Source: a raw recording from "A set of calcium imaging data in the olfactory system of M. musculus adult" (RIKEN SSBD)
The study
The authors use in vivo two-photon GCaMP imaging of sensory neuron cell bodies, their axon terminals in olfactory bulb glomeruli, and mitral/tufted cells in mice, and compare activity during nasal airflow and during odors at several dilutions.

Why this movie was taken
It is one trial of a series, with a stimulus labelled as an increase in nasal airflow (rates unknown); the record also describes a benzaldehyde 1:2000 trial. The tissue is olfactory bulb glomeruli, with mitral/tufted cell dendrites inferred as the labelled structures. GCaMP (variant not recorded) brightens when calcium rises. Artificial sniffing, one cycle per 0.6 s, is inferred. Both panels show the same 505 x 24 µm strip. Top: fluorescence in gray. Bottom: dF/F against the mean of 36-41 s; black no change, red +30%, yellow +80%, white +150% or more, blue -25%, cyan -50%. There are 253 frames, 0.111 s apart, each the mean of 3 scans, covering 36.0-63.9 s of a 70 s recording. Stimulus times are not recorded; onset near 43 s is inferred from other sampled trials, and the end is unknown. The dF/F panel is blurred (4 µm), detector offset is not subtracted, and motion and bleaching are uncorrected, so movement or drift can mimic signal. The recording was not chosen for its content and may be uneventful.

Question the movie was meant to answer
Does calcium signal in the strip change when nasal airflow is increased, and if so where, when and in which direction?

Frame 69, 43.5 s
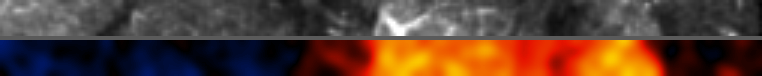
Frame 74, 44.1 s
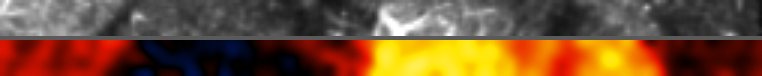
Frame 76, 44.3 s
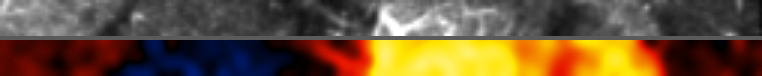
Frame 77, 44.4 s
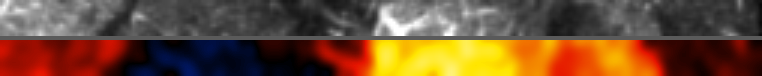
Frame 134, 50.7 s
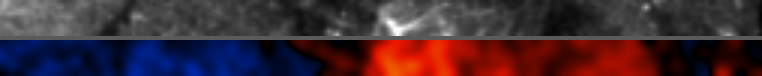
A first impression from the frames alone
The sustained calcium level decays several-fold while the sniff-by-sniff swing stays about the same. Seen, using values in the notes: near 44 s the block dips from about +85% to +70% between sniffs, a swing of about 15%. By 50.7 s it runs from about +19% to +36%, and by 54.9 s from about +10% to +27%, still about 17%. The kymograph shows ripple throughout a falling mean. Simple adaptation that weakens every sniff response equally should shrink both. Inference: a phasic sniff-locked input that adapts little may sit on a tonic component that adapts strongly, such as sustained release, persistent tuft depolarization or accumulated calcium. GCaMP nonlinearity near the first peaks could hide a larger early swing.

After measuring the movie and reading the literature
Sniff ripple also fades during strong airflow
When air flow through one mouse's nose was increased, calcium in a smell-processing unit jumped and then sank over about ten seconds, and the sniff-by-sniff ripple on top shrank too, by about a third, so this one recording does not require two separate signals.

One airflow trial and one odor trial of the same field are all there is, and the cause could not be tested directly: there is no no-airflow floor, replicate or flow trace.

Raising nasal airflow lifts calcium sharply in the middle glomerulus and the one to its right. The level then sinks over about ten seconds with a ripple at every 0.6 s sniff. The first reader proposed that the level decays while the ripple does not, and so that a little-adapting phasic input rides on a strongly adapting tonic one.

The sinking level is seen: 3.2-fold in the block. A constant ripple is not: it shrinks from about 0.22 to 0.15, ratio 1.44 (1.32-1.60), and declines in 14 of 15 strips. The left edge of the dendrite is the exception (0.98). The reader's early value came from the first stimulated cycle, which dips only 0.14; the next two dip 0.31 and 0.30. Nearby tissue shows almost no ripple and the image shifts by less than 0.1 pixel, so lateral movement is not the cause. Averaging of three scans scales the ripple equally early and late, but hides its shape (inference).

A mismatch survives: level falls more than ripple in 15 of 15 strips, even measured from the post-stimulus level. Is a second component needed? Probably not here. With autocorrelation allowed for, a tonic term is not preferred in any of 3 airflow regions, and the observed ripple loss lies inside the prediction of a single adapting sniff response in 3 of 3. Against this, all three sit on the low side of that prediction, an earlier uncorrected fit favoured a tonic term in two of three, and the fits have loosely determined floors and kernels. Overlapping transients plus adaptation are sufficient; a separate tonic component is neither shown nor excluded.

Saturation is unlikely: the block reaches 1.31 with benzaldehyde and still ripples strongly. So is slow build-up: the signal reaches 0.83 within the first stimulated sniff.

The odor trial is the better lead. In the block the ripple shrinks 1.5-fold while the level holds, and a free single-response model misses this. The parametric fits there were poor, and a tonic term was clearly favoured only in the right glomerulus.

Tonic and sniff-locked glomerular components are published in rat (PMC3398873), and diverse adapting and tonic drive in mouse (PMC8059884). What is left is an airflow example from one trial. The probable source paper could not be opened (inference). Repeated airflow trials at 28 Hz with a no-airflow floor and a glutamate sensor would settle it.

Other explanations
1. Phasic input plus a separately adapting tonic component (the reader's idea). For: the low-side swing ratios in 3 of 3 regions; in the right glomerulus under odor a tonic term is preferred by BIC 19 and the observed ratio 1.37 is at the edge of the single-kernel prediction (P 0.03); in the odor block swing falls 0.34 to 0.24 at an unchanged pedestal, whereas a free-amplitude single kernel predicts 0.26 to 0.28. Against: not preferred in 0 of 3 airflow regions after the autocorrelation correction means no support there; the swing itself adapts; the odor block dissociation is opposite in sign. Likelihood as an important part: 0.28.
2. Indicator saturation hiding a larger early swing. Against: the block reaches 1.31 under odor with swings near 0.35, above the airflow maximum 0.94; a saturation term did not improve BIC. Mild compression not excluded. 0.05.
3. Slowly accumulated calcium as the pedestal. Against: dF/F reaches 0.83 within the first stimulated sniff. 0.03.
4. Longer or less synchronous bursts at high drive. Untested: needs the raw 28 Hz scans, not available. Overlaps with 1.
5. Motion or global brightness ripple. Against: neighbouring regions and sub-0.1-pixel shifts; axial movement is not measurable. 0.02. Bleaching may add to the low post-stimulus level, though glomerulus 2 and the far-right region return to about zero or above.

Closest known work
Nearest: PMC3398873 (opened): rat bulb, voltage-sensitive dye, imposed sniffing. Glomerular odor responses have a tonic component with a superimposed phasic sampling-locked one, differently dependent on flow rate and inspired volume. Same: the pedestal/ripple description and imposed sniffing. Left as new: mouse GCaMP, an airflow step without added odor, and separate early/late numbers for pedestal and swing, from one trial.
PMC8059884 (opened): glutamate and calcium on mouse MT dendrites; inhalation-linked transients, tonic components, adaptation and facilitation varying with odor and glomerulus. Differs: odor; passages read use a begin-to-end index, not separate pedestal and swing.
PMC8578712 (opened): inhalation-linked transients 'atop a sustained signal' in OSN terminals; adaptation of glutamate drive reduced by postsynaptic blockers. Differs: odor, pharmacology.
PMC6597857 (opened): inhalation-linked GCaMP6f; long transients that may set tonic excitability; few clean-air responses. Differs: 0.25 Hz inhalation.
PMC7378796 (opened): baseline sniff-locking in OSN, MC and TC signals; cites Iwata 2017. PMC4672005 (opened): spiking adaptation over sniffs to odor. PMC3610170 (opened): sniff-modulated MTC activity. PMC3027679 (not opened): flow-rate effects on rat odor responses. Only passages around search words were read.

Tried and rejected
Constant swing in the block: rejected, ratio 1.44; near-constant only at the left edge of the dendrite. Saturation: not supported. Slow accumulation: contradicted by the one-sniff jump. Global motion or brightness ripple: rejected by neighbouring regions. Clipping: none in the airflow dF/F regions. Aliasing at 5.4 frames per cycle: handled by harmonic fits. Swing over instantaneous fluorescence is about 0.12-0.15 in the block throughout the stimulus but 0.04-0.05 after it, so not a fixed modulation depth; this near-constancy during the stimulus is unexplained. Tonic term: apparent gain in a check disappears after autocorrelation correction under airflow. Not run: replicate trials, 28 Hz analysis, no-airflow floor (data absent).

